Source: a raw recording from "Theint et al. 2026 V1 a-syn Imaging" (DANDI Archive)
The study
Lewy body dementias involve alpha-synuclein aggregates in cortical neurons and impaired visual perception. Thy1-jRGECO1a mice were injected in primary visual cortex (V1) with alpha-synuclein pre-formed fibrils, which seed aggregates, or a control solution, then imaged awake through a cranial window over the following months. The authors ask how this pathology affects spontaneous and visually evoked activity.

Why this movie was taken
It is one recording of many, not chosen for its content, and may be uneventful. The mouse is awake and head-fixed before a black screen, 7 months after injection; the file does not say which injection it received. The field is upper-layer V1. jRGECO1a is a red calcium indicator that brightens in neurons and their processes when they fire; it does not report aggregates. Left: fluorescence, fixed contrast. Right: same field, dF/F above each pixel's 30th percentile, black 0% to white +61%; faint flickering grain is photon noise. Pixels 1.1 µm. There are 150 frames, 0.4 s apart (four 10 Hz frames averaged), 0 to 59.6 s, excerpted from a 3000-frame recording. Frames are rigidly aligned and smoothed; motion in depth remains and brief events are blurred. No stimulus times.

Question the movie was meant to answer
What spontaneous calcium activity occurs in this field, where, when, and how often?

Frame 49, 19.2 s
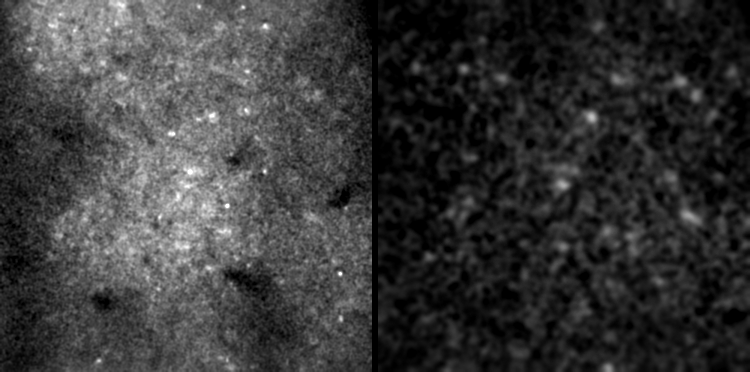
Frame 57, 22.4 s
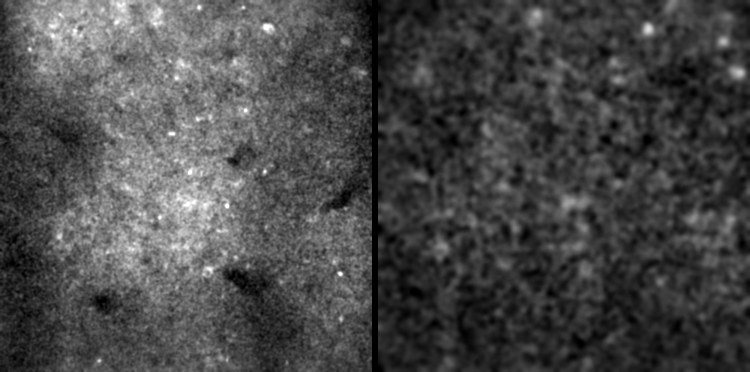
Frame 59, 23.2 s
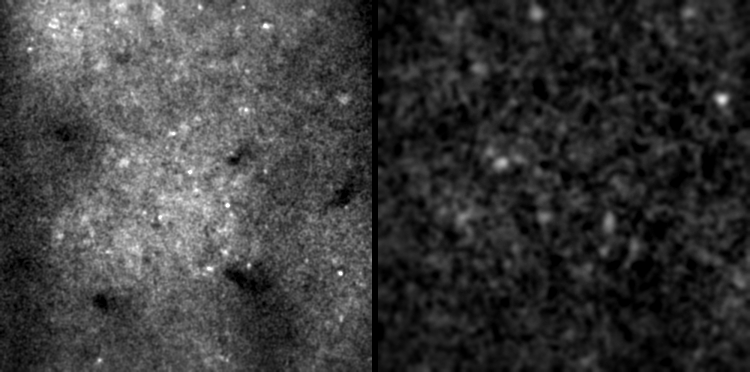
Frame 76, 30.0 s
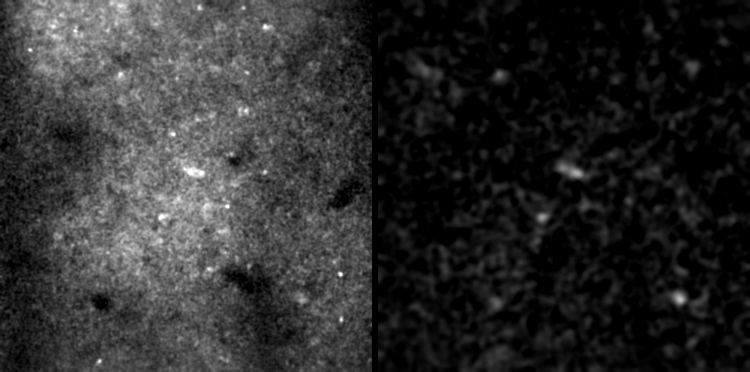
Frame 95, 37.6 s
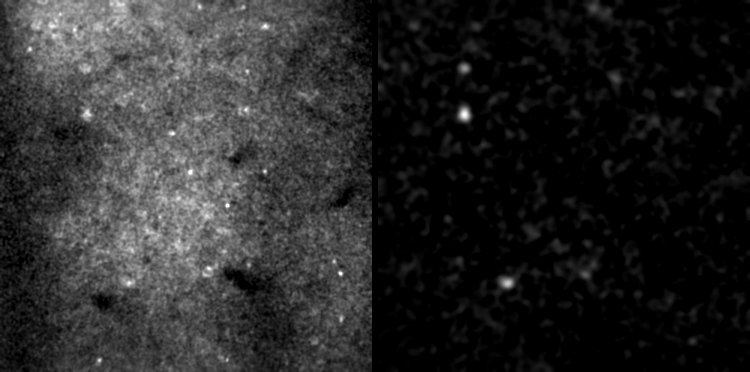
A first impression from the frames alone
A thin active line joins two sources, and the elongated one peaks before the compact one. Seen: at 30.0 s the elongated source is stronger and the compact spot weaker. At 30.4 s the elongated source has faded, the compact spot is stronger, and a faint curved line runs between them, with a weaker continuation to the right. Surrounding neuropil is among the dimmest of the movie, so a general rise cannot draw the line. The notes covered 30.0 s as 'perhaps a soma with its dendrite' but did not report the linking line or the change in balance. Inference: this may be one neuron with a long in-plane dendrite, in which dendritic calcium leads or outlasts somatic calcium, or an axon or dendrite passing two separate cells. Dendritic calcium events that are partly independent of the soma are known in cortex. A line built from chance noise grains remains possible because it is clear in only one displayed frame.

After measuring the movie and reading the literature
Three spots, probably not one linked cell
What looked like one long bright cell joined by a thin line to a second cell is better read as three separate spots that lit up together once and otherwise lit up apart, with a faint line that was seen in a single frame and was not detected at their other events.

What cannot be tested comes first: no 10 Hz frames, no z-stack and no other excerpt of this recording were available, so whether these lights are cell bodies or processes is unknown. One event in one movie is judged.

The first reader saw an elongated source, a compact spot and a thin line between them, and suggested one neuron whose dendrite leads its soma. The lights are real. The one-neuron reading is not supported.

The elongated source has two peaks 17 µm apart, A1 and A2, with a dip between them in frame 76. A1 lights without A2 or the compact spot B in 4 of 5 onsets, A2 alone in 3 of 4 (one at threshold), and B without either above threshold in 3 of 4. Outside this event their correlations run from -0.13 to 0.08. Soma and dendrite should share most events; in layer 5 V1 cells nearly all distal events are seen proximally (PMC6974354), though cell type and indicator differ.

The line is present in frame 77. My first strip overlapped A1, so I masked the sources: the line still stands at 11.9%, z 4.0, and is absent in frames 76 and 78. The path was chosen on that frame; against freely chosen paths it is a 1-10% event, depending on the statistic. In B's four other active frames the masked strip averages 1.1 +/- 1.5%, against 6.4% expected by scaling, although one of the four reads 5.2%. Thin lines are hard to detect: an implanted 10% line passes the path test in 2% of trials. A faint process from B is therefore possible, about 20%.

Pure coincidence is also unlikely. A1, A2 and B sharing an onset by chance has probability 0.0035. Frame 76 held six sources against a mean of 3.3, including one 178 µm from B, so a shared population event explains the joint onset better than a link. Such co-activity is known in spontaneous activity of mouse visual cortex (PMC8376248).

A fades while B still rises, the largest such step of 149. Onset order is hidden by averaging four frames. With a half-decay of 110-180 ms in these mice (PMC6181368), longer firing by B is the simplest cause; this is inferred. Smoothing could fuse A1 with A2 and help grains form a line, but could not make the three sources.

None of four other movies shows a clear excess of linked pairs (pooled p 0.35), with low power. The source paper could not be opened, and the injection is unknown, so nothing here bears on alpha-synuclein.

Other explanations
1. One neuron, B the soma and A its in-plane dendrite, dendrite leading: about 5%. For: shared onset, triple coincidence p 0.0035, line in frame 77, A fades first. Against: A1, A2 and B each mostly fire apart (4 of 5, 3 of 4, 3 of 4 onsets), near-zero correlations outside the event. In layer 5 V1 neurons about 3% of tuft events are branch-specific (PMC6974354); that is another cell type and indicator.

2. B has a real faint process towards A, but A1 and A2 are other cells: about 20%. For: clean strip z 4.0 at B's brightest event, 5.2% in frame 2, low power for thin lines. Against: 1.1 +/- 1.5% over B's four other active frames, line-B r -0.01 outside the event.

3. Another axon or dendrite passes both: about 8%. It fits a single appearance; nothing else supports it.

4. Motion or focus artefact: about 2%. Shifts and sharpness are ordinary.

Timing: A before B most simply means separate cells firing for different durations. Thy1-jRGECO1a half-decay is about 110-180 ms (PMC6181368). Inferred, not tested.

Processing: averaging four 10 Hz frames can hide true onset order and merge sequential activity into one frame. Smoothing (1 px, and 2.8 px in the right panel) fuses A1 with A2 and can join grains into a line. The 20% excerpt limits how often repeats can be seen. It is a single plane, so processes above and below overlap within its depth. Processing could therefore have made the elongated shape and helped make the line, but not the three bright sources.

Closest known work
Nearest opened: PMC8376248 (passages), co-active layer 2/3 ensembles in spontaneous activity of awake mouse visual cortex. Same: scattered sources brightening together. Differs: GCaMP6, multiplane, over weeks. Nothing new is left beyond this once the link is set aside.

PMC6974354 (opened, passages): soma, trunk and tuft calcium in layer 5 neurons of awake mouse V1. Same: the soma-dendrite question. Differs: sparse, reconstructed cells; distal events nearly always accompany proximal ones; warns that overlapping processes give false local signals.

PMC6181368 (opened, passages): Thy1-jRGECO1a lines, half-decay 110-180 ms.

PMC11838422 (opened, passages): neuropil contamination of jRGECO1a creates false correlations in V1.

PMC8643497 (opened, passages): more spontaneous activity and synchrony in somatosensory layer 2/3 nine months after striatal fibrils; no dendritic links.

PMC5686812 (abstract opening only, not opened): dendritic calcium in Alzheimer model mice; a lead only.

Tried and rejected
- One linked neuron: not supported.
- My first line strip: withdrawn for correlations and repeats, because 46 of 213 px lay in A1 and gave r 0.52 with A1. Replaced by the masked strip.
- Its brightness in frame 49 was also used against the line; that does not survive masking. Frames 7 and 65 do.
- Translated-strip p (0.0055 old, 0.0069 masked): not taken as proof, since the path was fitted to that frame. The free-path null gives about 1-10%.
- Implanted lines: 0.7% pass with nothing added, 2% at 10%, 51% at 20%, 95% at 30%, so a failed path test is weak evidence.
- Chance alone for the shared onset: rejected, p 0.0035 for A1, A2 and B together.
- Motion, duplicates, saturation: no explanation.
- Side finding: B and C share 3 onsets (frames 1-2, 76, 92); r 0.64, largest circular shift 0.33; 0.41 without frames 76-77, highest of 153 sources for B. Found while looking, three events, ordinary co-activity.
- A streak at upper right in frame 78 was not tested.

